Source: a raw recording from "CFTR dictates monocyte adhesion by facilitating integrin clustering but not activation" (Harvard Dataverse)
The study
The authors ask how the chloride channel CFTR, mutated in cystic fibrosis, affects monocyte adhesion and the integrins involved. This collection holds flow-chamber recordings from three experiment days, with or without the chemokine CCL2 and with 0, 10 or 50 µM CFTR inhibitor, to compare monocyte behaviour under flow.

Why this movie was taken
It is one field of the condition with CCL2 and no inhibitor (15 September 2022). The run is labelled '5P10I10CCL2'; the paper describes a chamber coated with P-selectin and ICAM-1. The monocytes' source is not recorded for this assay (other folders use human blood monocytes). 'Adherence' names the assay, not what each cell does. The image is transmitted light with DIC-like relief; nothing is fluorescent, and integrins cannot be seen. Dark bands at top and bottom appear to be channel walls. Flow runs right to left (inferred). Single panel, 512 x 512 px, about 0.97 µm per pixel (inferred); 30 raw frames 0.1 s apart, 0 to 2.9 s (rate inferred, no timestamps), without registration or shading correction. Shear stress and time since flow began are unknown; no addition during the movie is recorded. Cell density differs between fields.

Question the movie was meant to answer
Over about 3 s of flow, which cells move, which stay in place, and how does each moving cell travel?

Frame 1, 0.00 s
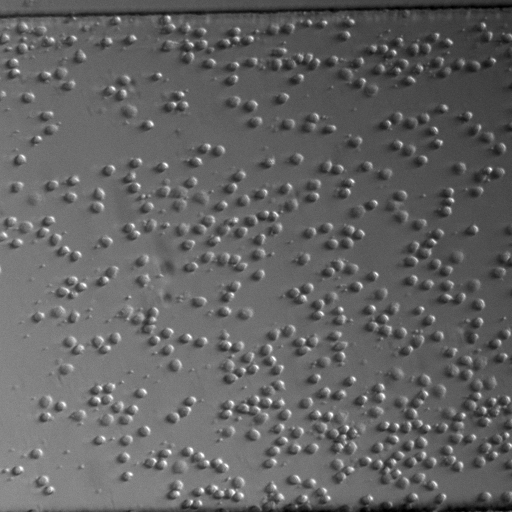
The system is a stripped-down vessel wall: monocytes flow through a chamber whose floor replaces inflamed endothelium with P-selectin and ICAM-1. In leukocytes generally, PSGL-1 on the microvilli forms brief, fast-breaking bonds with P-selectin, so a cell pushed by flow tethers and rolls. CCL2, acting through its receptor CCR2, can then signal the β2 integrins LFA-1 and Mac-1 to extend and grip ICAM-1, turning rolling into arrest. CFTR is uninhibited here, so this field shows how the cells behave with the channel available. The next three seconds test which cells the drag can move, and whether they go smoothly, in steps, or freely in the stream.

At this moment several hundred cells crowd the floor between the channel walls, many in pairs, short strings and clusters. Most share one sharp focal plane, which suggests they have settled on or near the substrate. They are nearly all round and about 12 µm across, with little sign of the flattening seen when monocytes spread. A few larger, blurred cells probably lie above that plane. The tiny particles among them could be platelets or debris. A single frame cannot separate arrested from rolling cells, and roundness fits both.

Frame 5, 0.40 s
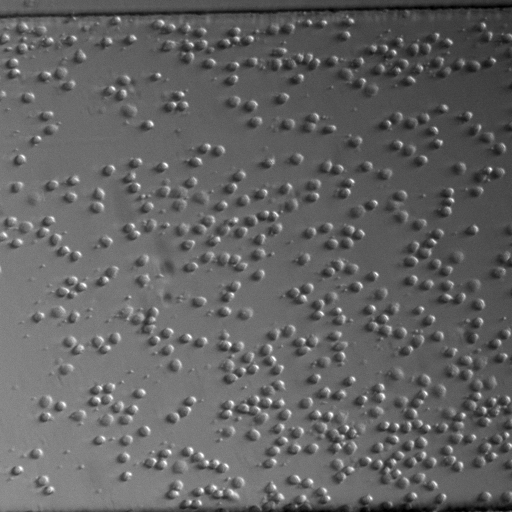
The monocyte population is mostly holding its ground: nearly every round cell, single or clustered, keeps its place and its neighbours for 0.4 s. At a typical rolling speed of several µm/s, a cell would have shifted visibly, so most are arrested or creeping at no more than a micrometre or two per second. That fits ICAM-1 held by CCL2-activated β2 integrins, although P-selectin tethers could also hold cells if the drag is low.

A few cells do yield. Beside the upper channel wall, what appears to be one cell shifts about 8 µm, mainly downstream, while the cell touching it stays put. This is roughly 20 µm/s, more like rolling or a brief slip around its neighbour than free flow. A few cells near the lower wall move downstream by only a few micrometres.

The blurred cells also stay put, so they are probably attached rather than drifting in the stream, even if they sit outside the focal plane.

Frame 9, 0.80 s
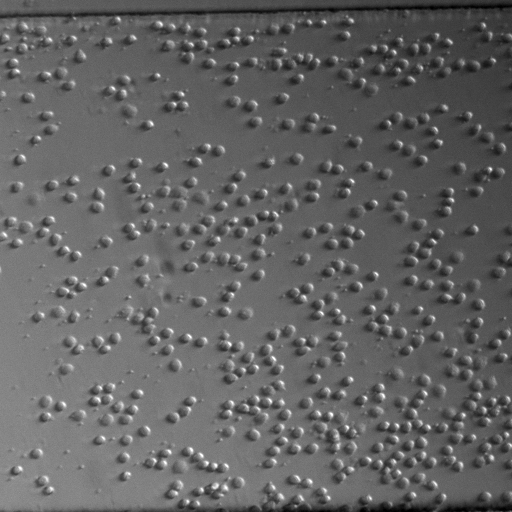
Most monocytes stay arrested through a second 0.4 s, so the drag is still too weak to break their adhesion. A small minority now behaves like slow rollers: scattered cells, some with no neighbour touching them, shift between a fraction of a micrometre and about 2 µm downstream, or roughly 1–5 µm/s. Small increments spread over the interval suggest continual bond turnover, with P-selectin bonds probably breaking at the rear as new ones form ahead. A cell cut loose would travel much farther, though spin is not resolved here, so rolling is inferred from speed.

The cell beside the upper wall drops from about 20 to about 5 µm/s and is almost still by the end, as if it is gaining bonds after its slip.

Crowding bends other paths. In a cluster near the lower wall, rear cells are carried about 10 µm within a few tenths of a second and ride up around or over those ahead. In a denser group farther from that wall a cell comes to overlap the one downstream. The arrested cells act as obstacles, and perhaps as adhesive surfaces, for those still moving.

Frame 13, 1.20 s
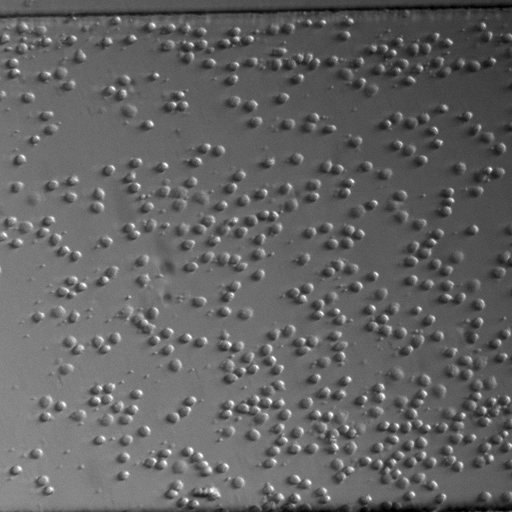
Adhesion remains split: most monocytes stay arrested, while the mobile cells alternate between holding and giving way. The cell beside the upper wall stays almost still at first, then covers nearly all of its 7 µm advance in about 0.2 s and holds again. This hold, slip and hold fits a few P-selectin bonds carrying the load, failing together, and being replaced. In a mid-field string, another sharp cell slips about 5 µm between its neighbours within 0.1–0.2 s and then stays against them.

Near the lower wall, one cell in a short string slides several micrometres downstream and sideways around the cell ahead. In the neighbouring cluster, cells crowd together and overlap as one continues over or past the others. Contact therefore redirects or stacks moving cells, probably without dislodging firmly held ones.

Isolated slow rollers advance between a fraction of a micrometre and 2 µm, about 1–5 µm/s. Such persistence fits repeated bond turnover, but drag-driven creep is also possible. One cell in the dense upstream part of the field, which had slid about 3 µm against its neighbours, now stays put, so a mobile cell can halt, though contact may be what stops it.

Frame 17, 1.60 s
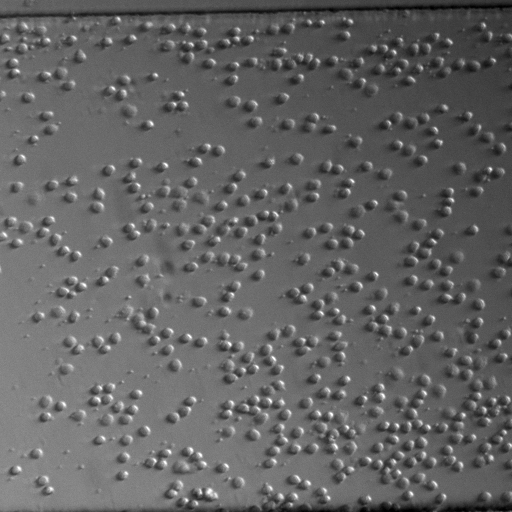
Most monocytes still resist the flow, and the few mobile ones keep travelling along the floor, redirected by other cells. In the short string near the lower wall, the cell that had been sliding around its neighbour clears it and is carried onto the large blurred cell just downstream, overlapping it while still in motion. It covers about 20 µm in 0.4 s, much faster than the steady rollers, as if losing contact with the neighbour released it. Adherent monocytes can capture passing ones through L-selectin and PSGL-1 (PMC6527602), but simple obstruction would explain the earlier delay too. Its departure exposes a thin strand trailing upstream from the neighbour, possibly a membrane tether stretched by the drag, of the kind seen in neutrophils rolling on P-selectin (PMC4928115). The overlapping cells in the neighbouring cluster also continue to rearrange.

The cell beside the upper wall advances another 4 µm, about 10 µm/s, so it is still rolling or slipping without arresting. Isolated slow rollers gain at most about 1 µm. No cell clearly detaches into the stream, so mobility here still means incomplete adhesion.

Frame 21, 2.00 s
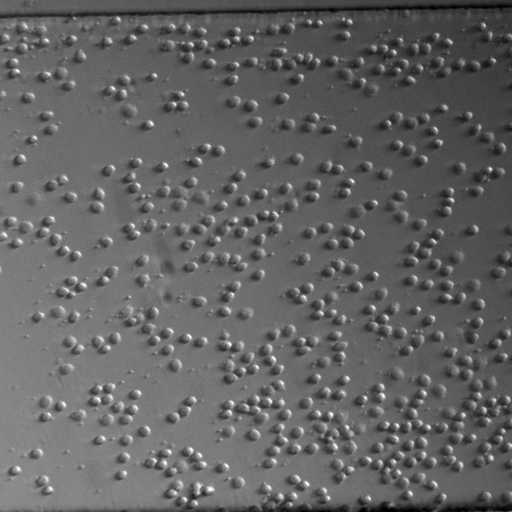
Most monocytes remain arrested, and movement among the few others is again stepwise, as expected if a handful of bonds hold a cell until they fail and the drag pushes it to its next hold. In the sparse downstream part of the field, a cell barely moves until about 1.7 s, then shifts 8 to 10 µm and ends up against the next cell downstream. Another pulls away from a mid-field string and travels about 8 µm early in the interval, then slows beside a blurred cell, while the cells it left stay put. Both stop near neighbours, which suits obstruction or cell-cell capture; new P-selectin bonds with the floor could do the same.

The large blurred cell near the lower wall does not hold the cell carried onto it: within about 0.2 s a sharp cell, almost certainly the same one, has crossed to its downstream side and slowed there, and the blurred cell has not moved. The cell beside the upper wall advances about 4 µm, mostly in the first 0.1 s, and then nearly stops. Most isolated rollers creep only about 1 µm.

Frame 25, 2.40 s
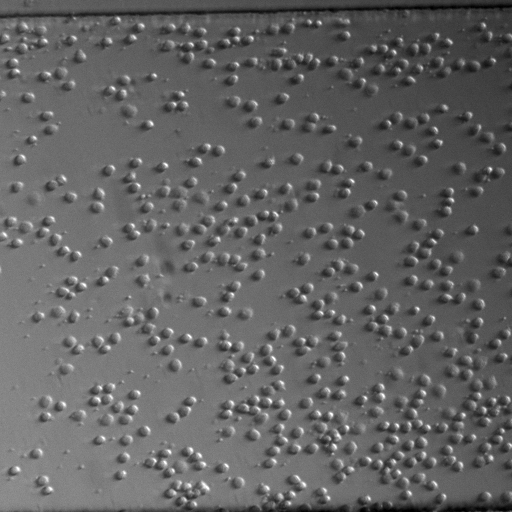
Crowding now does much of the steering: monocytes that the floor fails to hold pile up against arrested ones. In the dense group toward the lower wall, one upstream cell leaves its partner and slides about 10 µm by about 2.3 s, onto neighbours that already overlapped, so the group becomes a tight rosette. The partner and the blurred cell behind it stay put. The pull could come from L-selectin and PSGL-1 contacts between cells, but drag pressing a mobile cell onto fixed ones is enough to explain it.

Nearer the lower wall, the stacked cluster loosens. Its overlapping members slide downstream by roughly 5 to 10 µm and spread out, and the leading one comes up against an arrested pair. The stack is therefore being reshuffled onto new obstacles rather than held as a stable aggregate.

The cell that stepped forward in the sparse downstream area stays beside its neighbour, gaining only about 1 µm. That supports capture or obstruction, though not yet integrin arrest. The cell beside the upper wall slows to about 7 µm/s. Most others remain fixed, and none clearly enters the stream.

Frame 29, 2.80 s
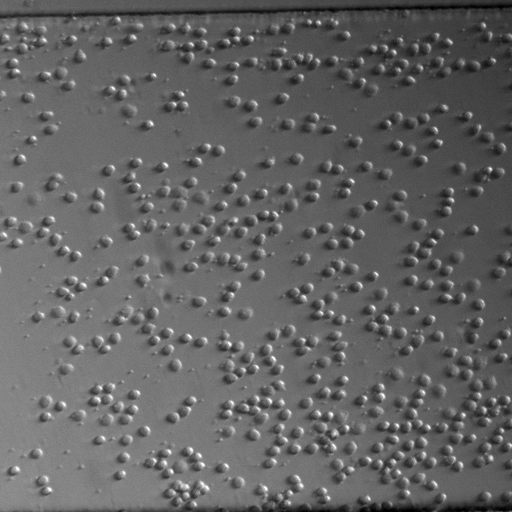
Most monocytes finish the interval where they began it, so a large, stable adherent fraction coexists with a few cells that keep losing their grip. In the mid-field cluster, the sharp cell that slipped beside a blurred one barely moves until about 2.5 s, then slips roughly 8 µm in 0.2 s and holds again, while the blurred cell it leaves stays put. This hold, slip and hold suits a few load-bearing bonds failing together and the cell re-tethering. Escape from a neighbour's grip could look the same.

Beside the upper wall, a different cell from the roller followed so far does likewise: farther upstream, after creeping only about 5 µm, it slips about 10 µm, mostly within 0.2 s, and stops. The roller itself gains only about 2 µm and then blurs, perhaps because it is moving fast or beginning to lift.

The cell in the sparse downstream area works about 4 µm around its neighbour, and a thin strand now trails behind it, possibly a tether under load. The rosette stays together while its members rearrange, and isolated rollers advance 1 µm or less. Most cells resist this drag throughout, but three seconds cannot show whether β2 integrins or P-selectin hold them, or CCL2's contribution.

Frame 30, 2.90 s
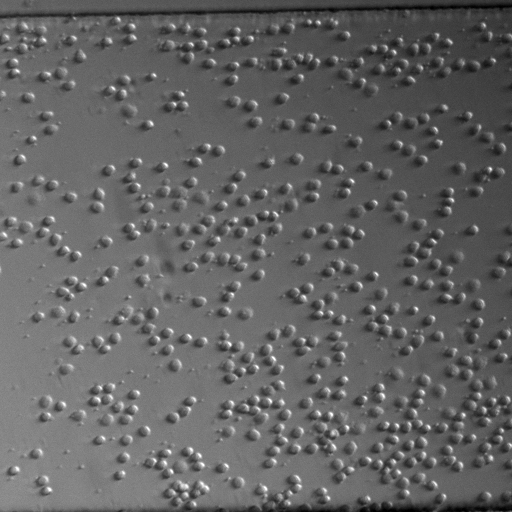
The adherent majority does not yield in this last 0.1 s, but one monocyte briefly escapes its holds. In the downstream part of the field, a cell overlapping its neighbour disappears from that place, and what is almost certainly the same cell reappears about 18 µm farther downstream, beyond the neighbour. The neighbour does not move. The strand that trailed from the cell is gone, and a small fragment remains on the floor at its upstream end. This suggests that a tether to the floor held the cell and then failed, although the fragment could be a particle that was already there. Neutrophils rolling on P-selectin likewise jump forward when a load-bearing tether breaks (PMC4928115). At roughly 180 µm/s, the jump is about twice as fast as the quickest earlier slips and perhaps closer to free travel near the floor than to bonded rolling. The movie ends before showing whether it re-tethers.

The blurred roller beside the upper wall is sharp again, about 6 µm downstream, so a brief fast slip explains its blur better than lifting. The contrast remains between firm holding by most cells and intermittent failure in a few.

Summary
Monocytes resist drag through bonds to a P-selectin and ICAM-1 floor, and they move when too few bonds carry the load. In leukocytes generally, selectin bonds break quickly and permit rolling, while chemokine-activated β2 integrins produce arrest.

Here most cells held their places from 0 to 2.9 s, staying round; about nine in ten shifted less than 1 µm. A minority gave way. Isolated cells crept about 4–8 µm in total, roughly 2 µm/s. The cell beside the upper wall covered about 35 µm, averaging 12 µm/s, but in slips of 3–7 µm separated by near-stationary holds.

Between 0.4 and 1.6 s, crowding bent paths around arrested neighbours near the lower wall. The stacked cluster there later spread downstream onto an arrested pair, while by 2.3 s another group had tightened into a rosette. One cell in the sparse downstream area held until about 1.7 s, stepped to a neighbour, and was almost certainly the cell that jumped 18 µm at 2.9 s, just after a thin strand had appeared behind it. The molecules bearing the load are not visible.

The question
The movie answers this partly. Most monocytes stay in place, as 0.00 and 2.90 s show. Movers use several modes: slow creep by isolated cells (0.00 to 2.90 s); hold-and-slip steps (the upper-wall roller throughout; another cell along that wall at 2.3–2.6 s; the mid-field cell at 0.8–0.9, 1.6–1.8 and 2.5–2.7 s; the sparse downstream cell at 1.7–2.0 and 2.8–2.9 s); and passage around or over neighbours near the lower wall (0.40 to 2.40 s). None was clearly followed from free flow into arrest, though at least one shifted about 3 µm by 0.8 s and then stayed put. Spin is unresolved, identities in crowds are uncertain, and three seconds cannot separate firm arrest from very slow rolling. One field cannot show what CCL2 or CFTR contributes. In two sparser fields from the same day without CCL2, about half or more of the tracked cells moved 2 µm or more, against about one in twenty here; that fits CCL2-driven arrest, but cell density and shear were not matched.

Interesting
1. Thin strands may be tethers. One trailed the stepping cell at 2.8 s and was gone when it jumped past its unmoved neighbour, leaving a small fragment on the floor; another trails from a cell near the lower wall after 1.4 s. Tether breaks cause jumps in neutrophils on P-selectin (PMC4928115). The strands are fairly certain, their nature is not: the fragment may be a particle, and the neighbour may also have obstructed or held the cell. Label membranes, record faster, and repeat with sparse cells.

2. Some cells hold for one or two seconds before slipping, including one along the upper wall after 2.3 s. A few shared bonds may fail in a cascade, though an unrecorded change in flow could contribute; slips at different times in different cells argue against a single surge. Confidence is moderate. Record faster with logged shear, and block P-selectin or β2 integrins separately.

3. The larger, blurred monocyte-like cells that could be followed stayed put even when others struck or passed them. They may be another subset, more strongly activated, damaged, or stuck at another height. Their immobility is fairly certain, their identity is not. Stain for CD14, CD16 and viability, image their contacts by interference reflection, and raise shear stepwise.

